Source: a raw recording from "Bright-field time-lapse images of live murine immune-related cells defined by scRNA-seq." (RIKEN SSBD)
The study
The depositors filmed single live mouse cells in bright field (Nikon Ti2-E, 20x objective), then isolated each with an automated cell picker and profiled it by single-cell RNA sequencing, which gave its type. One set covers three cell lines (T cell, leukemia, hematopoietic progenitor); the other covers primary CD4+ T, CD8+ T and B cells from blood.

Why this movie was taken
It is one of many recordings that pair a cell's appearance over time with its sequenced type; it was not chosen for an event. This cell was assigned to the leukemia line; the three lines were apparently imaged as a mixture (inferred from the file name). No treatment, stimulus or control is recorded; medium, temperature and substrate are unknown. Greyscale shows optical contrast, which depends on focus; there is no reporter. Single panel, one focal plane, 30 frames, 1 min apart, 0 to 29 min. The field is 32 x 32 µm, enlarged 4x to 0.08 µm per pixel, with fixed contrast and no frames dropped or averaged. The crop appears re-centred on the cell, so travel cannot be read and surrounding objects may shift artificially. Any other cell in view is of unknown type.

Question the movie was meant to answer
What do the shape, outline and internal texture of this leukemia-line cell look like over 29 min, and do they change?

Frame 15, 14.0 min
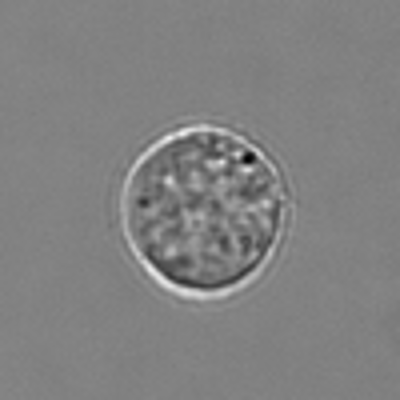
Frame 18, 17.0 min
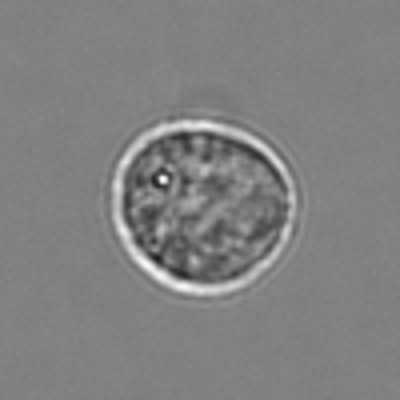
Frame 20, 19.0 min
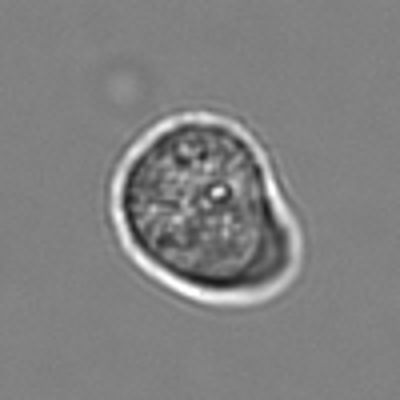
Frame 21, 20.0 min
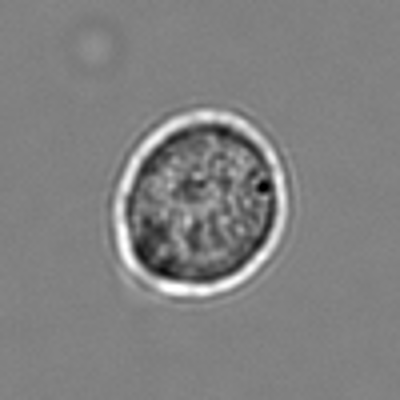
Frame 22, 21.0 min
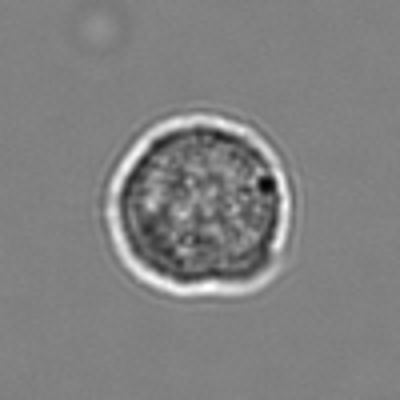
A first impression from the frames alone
The granule and the outside body sweep the same angle at constant radius, as if tethered to one turning cell. Seen: from 15 to 17 min the granule's bearing changes by roughly 100° in two steps. The blurred body outside turns the same way by about the same total, at nearly constant distance from the cell centre (about 8.5-9 µm by eye, close to touching the rim). It turns further by 18 min and only then moves away. The notes treated the body as debris and the granule's movement as rolling. Inference: free debris would not be expected to hold its radius and match an internal granule, so the body may have been attached or drawn round while the cell spun, then let go around 18-19 min. Against this, the mottling showed no matching turn, the granule changed from dark to bright, and the steps match less well minute by minute than in total. Drift of the cell past a fixed object, hidden by re-centring, could also give an arc.

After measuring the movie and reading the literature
Moving cell passed a stationary speck, no tether
In this one movie, a blurred speck that seemed to swing around a leukemia cell was standing still: the cell travelled about 22 micrometres past it in three minutes, and an image crop that follows the cell hid that movement.

The finding proposed that a blurred body outside a leukemia-line cell was carried round with an internal granule, as if tethered to one turning cell, and then released.

In the crop, the sweep is there. From 15 to 17 min the body's bearing goes from -15° through 48° to 88°, and the granule's from 43° through 94° to 147°: totals of 103° and 104°. The steps differ (63 and 40 against 51 and 53) and the radius is only roughly constant: 8.7, 8.4, 6.8, then 10.2 µm.

The crop follows the cell, so the question is what moved. The empty background carries a faint texture that can be matched between successive frames, with correlations of 0.62-0.73; unrelated movies gave at most 0.52 with no distinct peak. Joining the matches restores the cell's lost travel. With the body masked so that it could not drive the result, it stays fixed in 13 of 13 clear frames (SD 0.03-0.05 µm), while the cell ranges over more than 16 µm. A stationary object also predicts the 3 partly hidden views, at 14, 16 and 17 min, to within 0.16 µm, and lies outside the field before that. The cell moved 8.9, 5.4 and 8.1 µm from 15 to 18 min, past the body. Nothing was carried or released; the cropping alone produced the sweep.

No rigid in-plane turn was detected either: interior matches were no better than between unrelated frames, although imposed turns of 35-100° were recovered. The granule's change from dark to bright suggests a change of depth, perhaps rolling; this is inferred. The agreement of the total angles is left to chance, a weakness of this reading.

What the body is remains untested: debris on the dish and a spot in the optics would look alike. A weaker idea survives, that the fixed body steered the cell. Such an arc arose in about 1% of random-direction runs and for 0.09% of virtual points along the cell's real track. Both figures count against chance, but the criteria were set after seeing this arc, and there is one encounter. I give it 10%. Sliding round obstacles is already described in a model of amoeboid cells (PMC3150345).

None of 5 other movies showed a comparable passage, so the explanation could be tested on one event only. The record reports none of this, and no paper was found. A practical by-product: registering the background recovered cell travel in all 6 movies opened, apart from one unlinked frame.

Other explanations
1. Body attached to the cell and carried round (the finding): <1%. It would have to move in the laboratory frame; it does not in 16 of 16 frames.
2. Free debris dragged by flow: <1%, same evidence.
3. The cell turns in plane, independently of the body: 5-10%. Polar correlation peaked at 87° (0.23) for 15-16 min and -101° (0.14) for 16-17 min; unrelated frames gave median 0.228, 95th percentile 0.333; imposed turns of 35-100° were recovered within 2°, at 0.58-0.66 with added noise. No 51-53° rigid turn is detectable. Changing texture could hide one, and out-of-plane rolling is not excluded.
4. The cell is steered by, or briefly sticks to, the fixed body: about 10%. For: passage at 8.7, 8.4, 6.8 and 10.2 µm, then 10.2-16.5 µm for 11 min. Random step directions gave such a passage in 0.7% of runs (1.0% if overlap was forbidden; 0.17% with a 150° turn). A null that keeps the cell's real track and places virtual points at random gave 31 of 32,888 points with a similar closest approach (0.09%). Against: criteria were set after seeing this arc, so both figures exaggerate; one encounter; the separation later changes freely; the largest step came before the passage; no link is visible. Needed and not possible here: many encounters, faster imaging, z-stacks.
5. Registration driven by the body itself: excluded by masking it.

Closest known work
- PMC3150345 (opened, passages): computational model in which an amoeboid cell meeting an obstacle slides along and bypasses it, giving an impression that obstacles guide it. Same: a moving cell passing close round a fixed object. Differs: simulated chemotaxis, no real leukemia cell. It already covers the residual steering idea in principle.
- PMC11520405 (opened, passages): label-free time lapse of migratory immune cells (>10 µm/min) that leave focus, with false contact events in out-of-focus images and debris as a source of classifier error. Same: imaging artefacts that mimic cell contact. Differs: focus, not re-centring.
- PMC12137650 (not opened, abstract only): T-cell paths on curved landscapes.
A search for the re-centring artefact found nothing specific. Left as new: nothing biological. That fixed objects appear to move in a cell-centred crop follows from geometry.

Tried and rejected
- First automatic search for the body latched onto the cell's halo; replaced by a matched filter with a wider mask, which still could not place the body at 16-17 min, so a template on the unmasked part was used.
- Simple 2.5x brightening saturated the background.
- Automatic granule picking was confused by the dark rim in several frames, including 17-18 min; bearings at 15-17 min were checked by eye.
- Two-frame registration across 14-16 min was ambiguous (peak no better than the second); adjacent pairs and the joint solution succeeded.
- Interior rotation: no match above the null.
- First scan of the other movies missed the known body in the main movie, because the mask included it; discarded and repeated with a working positive control.
- Virtual-point null went against pure chance for the arc (0.09%); reported, and the steering probability raised from 7 to 10%.

